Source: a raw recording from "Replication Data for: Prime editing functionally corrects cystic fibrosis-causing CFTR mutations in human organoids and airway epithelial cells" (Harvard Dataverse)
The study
The authors apply prime editing to cystic fibrosis-causing CFTR mutations in human organoids and airway epithelial cells. CFTR function is tested in living rectal organoids with forskolin, which raises cAMP and so activates CFTR channels if they are functional; organoid size over time is the readout.

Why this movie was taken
It is one of many wells deposited as example and training data for the authors' organoid-analysis software, DETECTOR, and was not chosen for what it shows. It is experiment 151, position 10: organoids from donor line 426-CF, CFTR L227R. Whether this well was edited, and its treatment, are unknown; wells of one experiment may have been treated differently. Forskolin dose and addition time are not recorded; it is normally added at the start of recording. Single panel, grey, with no fluorescent marker: low-magnification transmitted light (inferred from appearance), one focal plane, so organoids at other depths are out of focus. 512 x 512 pixels, pixel size unknown. 13 frames, about 10 min apart over about 2 h (inferred from the stated assay duration; no timestamps). Fixed linear contrast, no registration, so the field may shift.

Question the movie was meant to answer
Does organoid size change during the forskolin assay, and if so when, by how much, and how uniformly across organoids?

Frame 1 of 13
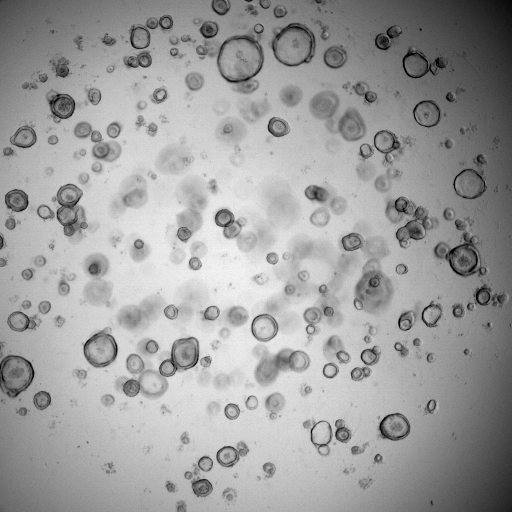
These are rectal organoids, each a closed ball of intestinal epithelium embedded in gel (normally Matrigel), its apical membranes facing a sealed lumen. Forskolin raises cAMP, and protein kinase A then opens apical CFTR if working channels are there. Chloride and bicarbonate leave through it, sodium and water follow, and the trapped fluid stretches the wall, so swelling reports CFTR function. L227R puts a charged arginine into a membrane-spanning helix; it is regarded as a severe mutation that leaves little functional channel, so unedited organoids should hardly swell, while successfully edited ones could.

At this starting point the population is very mixed. Many organoids are small, with thick, dark walls around a narrow lumen, but several are already large, round cysts with thinner walls and wide, clear lumens, some holding central material that is probably shed cells or mucus. Granular clumps between them look like dying cells or fragments.

Open lumens mean fluid has already accumulated, which is unusual for organoids with almost no CFTR activity. Restored CFTR is one possible explanation; other fluid transport, culture age or very early forskolin action are others. One frame cannot separate them. Already distended organoids may also have less room to swell, so growth must be judged against each one's own starting size.

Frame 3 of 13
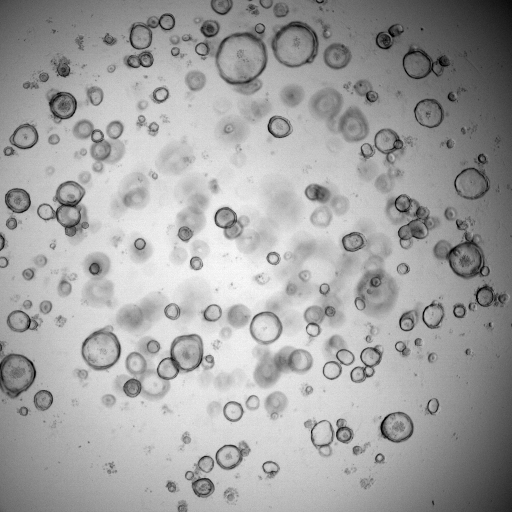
Many of the organoids are now filling with fluid. In about 20 minutes, far too short for growth by cell division, the clear cyst below the middle of the well widens by roughly a fifth, or about two-fifths in projected area, and its neighbours swell with it. The increase is already visible at frame 2 and continues through frame 3. Several smaller, thick-walled organoids open wider lumens behind thinner walls, as expected when secreted fluid stretches an existing epithelium. The granular clumps stay the same size, so this is not a change of magnification.

The response is uneven but graded: a typical organoid gains about a tenth in diameter and the largest cysts about 6-15%. A clear oval cyst near the bottom of the well lags at about 5%, much like some small, dark organoids. In rectal organoids, rapid forskolin swelling depends largely on CFTR, so working channels are probably present in the responders. A mix of edited and unedited organoids could contribute to the spread, but its continuity gives no clean split into responders and non-responders; differences in health, differentiation or wall stiffness could also produce it.

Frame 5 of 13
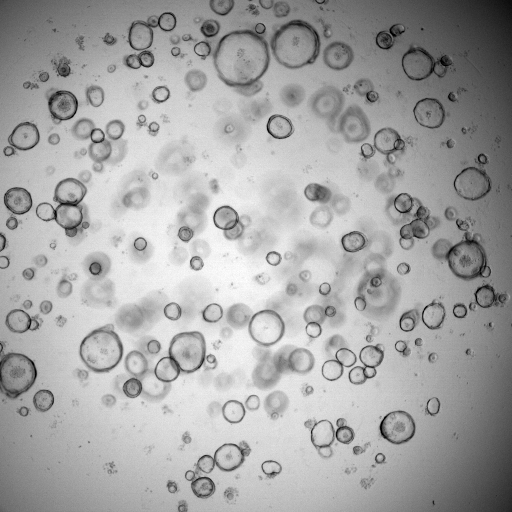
The responding organoids keep secreting fluid into their sealed lumens, without a visible plateau. The clear cyst below the middle of the well widens by roughly a tenth, in similar steps across frames 4 and 5. That is a smaller relative gain than its earlier fifth, but for a roughly spherical cyst it implies a similar added volume, so net fluid entry has probably not slowed much.

The largest cysts gain about 6-11% in diameter, so their distended walls have not yet stopped expansion, which weakens the idea that they had little room left. A dark-walled organoid near the centre also enlarges as its wall thins around a clearer lumen, as expected if existing cells are being stretched. No clearly followed cyst collapses, so their epithelial seals appear to be holding.

The clear oval cyst goes on filling slowly, becoming a little wider and rounder, so it is a weak responder and not a silent one. A few small, dark organoids barely change. Their persistent lag makes a short delay less likely, but does not separate missing CFTR function from poor health or a leaky wall.

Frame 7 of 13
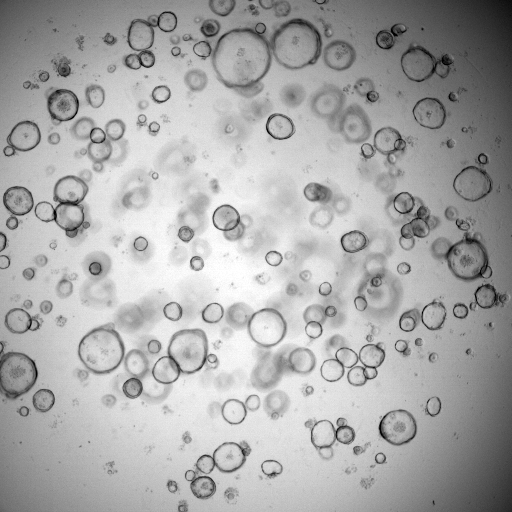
The responding epithelia are still secreting into their lumens at about the same rate. The clear cyst below the middle of the well widens by about 8%, against a tenth over the previous interval. If it is roughly spherical, that adds nearly the same volume as before, so the shrinking percentage reflects a bigger ball and gives no sign that secretion is easing. With too little time for many new cells, a steady volume gain means each cell is passing about as much net fluid as before, over an ever more stretched wall.

The largest cysts also widen by roughly 4-8%, so neither they nor most of the smaller responders have plateaued. Their outlines remain full, with no sign of rupture.

The clear oval cyst keeps rounding out slowly, while a few small, dark organoids barely change. A clear, dented cyst near the bottom of the well also widens slightly and is much larger than at the start, yet keeps its infolding where granular material is attached. Its lumen is therefore being filled; the fold is probably held by a stiff or tethered patch of wall and need not mean low secretion.

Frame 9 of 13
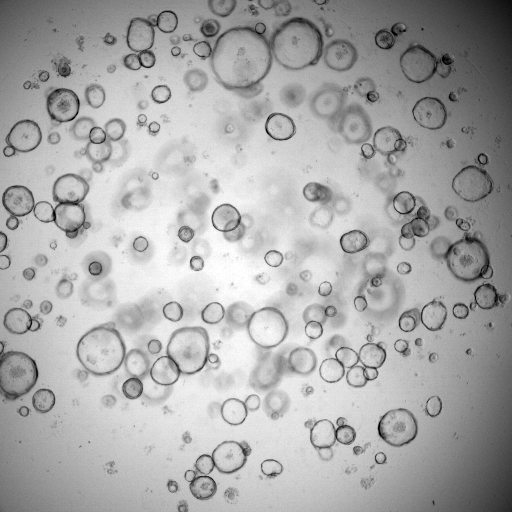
The responding epithelia are still moving fluid into their lumens about 80 minutes in, with smaller relative gains. The clear cyst below the middle of the well widens by roughly 6% and the largest cysts by about 4-7%, in small steps at both frames. For near-spherical cysts, a shrinking percentage is partly geometry, since the same added volume widens a bigger ball less. The volume gained remains close to that of the last interval, as expected if the same cells keep secreting at a steady rate.

The dented cyst near the bottom of the well widens by only about 4%, and its base stays indented where granular material adheres. Slow net filling with one tethered or stiff patch of wall would explain both, though a small leak is not excluded.

Several small, dark organoids remain nearly unchanged while others widen by about 5%, so the uneven response persists. No clearly followed cyst collapses.

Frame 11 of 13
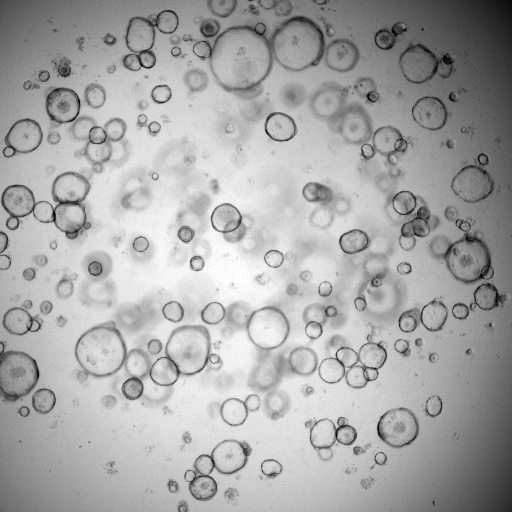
The responding epithelia are still secreting into sealed lumens about 100 minutes in, and the larger cysts show no plateau. The clear cyst below the middle of the well widens by roughly 5%, and several of the largest cysts by about 3-6%, in small steps at both frames. For roughly spherical cysts, this adds about as much volume as the previous interval did, so net fluid entry looks sustained. CFTR is probably still being held open by cAMP in these organoids, with little loss of fluid through their walls.

Immediate neighbours differ. A large cyst in the lower left of the well widens by nearly 6%, while the smaller clear cyst overlapping it in view has stopped. That smaller cyst had widened by about two thirds by frame 9, so it can secrete; lack of channels or of forskolin is an unlikely reason for its stall. Leak that now balances secretion, a stiffening wall, pressure from the neighbour or waning secretion fit better. A few small, dark organoids remain almost unchanged, and no clearly followed cyst collapses.

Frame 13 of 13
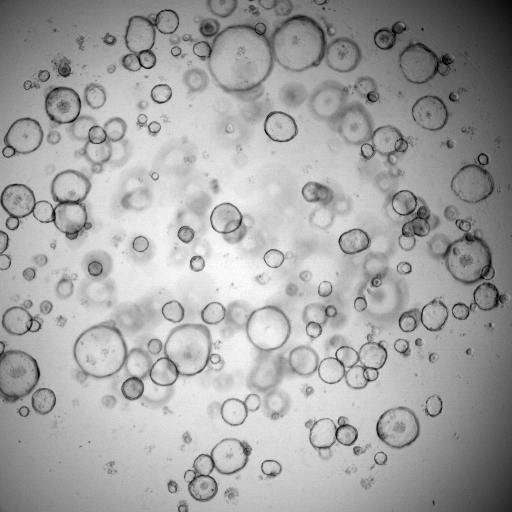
The larger responding epithelia are still secreting at the end of the recording, about two hours in, without a plateau. The clear cyst below the middle of the well widens by about 5%, and the largest cysts by roughly 3-5%, in small steps at both frames. For near-spherical cysts this is again about the same added volume, so chloride-driven fluid entry still outpaces leakage.

That clear cyst is now about 1.65 times its starting diameter, or about 2.7 times its projected area; the largest cysts have roughly doubled in area, and a typical organoid is 1.5 times as wide as at the start.

Some small organoids have reached a limit. The smaller clear cyst overlapping a growing one still does not enlarge, and the dented cyst near the bottom narrows by about 5%, a mild net loss of fluid after strong early swelling. A few small, dark organoids have hardly changed throughout. Responses are graded rather than simply on or off, so genotype alone may not explain them; allele number, maturity or leakiness could contribute. Sustained swelling supports working CFTR in many organoids, possibly after correction of L227R, but without an unedited or CFTR-blocked control it cannot show editing.

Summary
These rectal organoids are sealed epithelial balls. When cAMP opens functional apical CFTR, chloride and bicarbonate enter the lumen, sodium and water follow, and the wall stretches. At frame 1 thick-walled organoids sat beside already open cysts. Swelling was under way by frame 2 (about 10 min) and clear by frame 3, far too fast for cell division. Dark organoids opened wider lumens behind thinning walls.

Percentage growth per frame falls steadily, but the volume added does not: treating organoids as spheres, the clear cyst below the middle and most of the large cysts gain about as much volume per frame late as early. A fixed set of cells is therefore secreting at a nearly steady net rate for two hours. Many small organoids ease off sooner. The small clear cyst beside the large lower-left one widened by nearly 60% by frame 7, then stopped at about frame 9. The clear oval cyst slowly rounded and widened, and some dark organoids grew by about a third. The dented cyst near the bottom swelled early, then narrowed slightly after about frame 10. No clearly followed cyst collapsed by frame 13 (about 2 h).

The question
Partly answered. Organoid size clearly increases: the typical in-focus organoid widens 1.3-fold by frame 7 and 1.5-fold by frame 13 (about 2.3 times the area), so diameter and area grow fastest early while summed volume rises almost linearly. The clear cyst below the middle reaches about 1.65 times its starting diameter (about 2.7 times its area). The largest cysts reach about 1.3–1.6 times (1.7–2.7 times the area). Smaller organoids range from almost no change to about 1.9 times, so the response is widespread but uneven. Frames 1, 5, 7 and 13 show this best. Onset relative to forskolin is unknown, and out-of-focus organoids in the centre cannot be measured. Working CFTR is likely, but editing cannot be established without treatment information and unedited or CFTR-inhibited controls; two other wells of this experiment swell similarly, so they offer no non-swelling comparison.

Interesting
1. Starting size does not explain the uneven response. Absolute diameter gain rises with starting size, while fold growth averages about 1.5 in small and large organoids alike and varies widely within each size class. Channel function, cell number per wall or leakiness could set the spread. Fairly sure of the pattern for in-focus organoids, not of the cause; genotype single organoids after imaging, and repeat with CFTR inhibitor.

2. The small clear cyst beside the large lower-left one stops swelling at about frame 9 while its neighbour expands and it shifts slightly away. Compression, leak or waning secretion could stop it. The plateau is fairly sure, the cause a guess; a z-stack would show whether they touch, and luminal dye would test leak.

3. Dark central material stays compact as the wall moves outward, notably in the large cyst at the right. A cohesive mucus plug or shed cells could do this, though debris settled on the lumen floor would also look central. Low confidence; use side-view imaging with MUC2 and dead-cell stains.

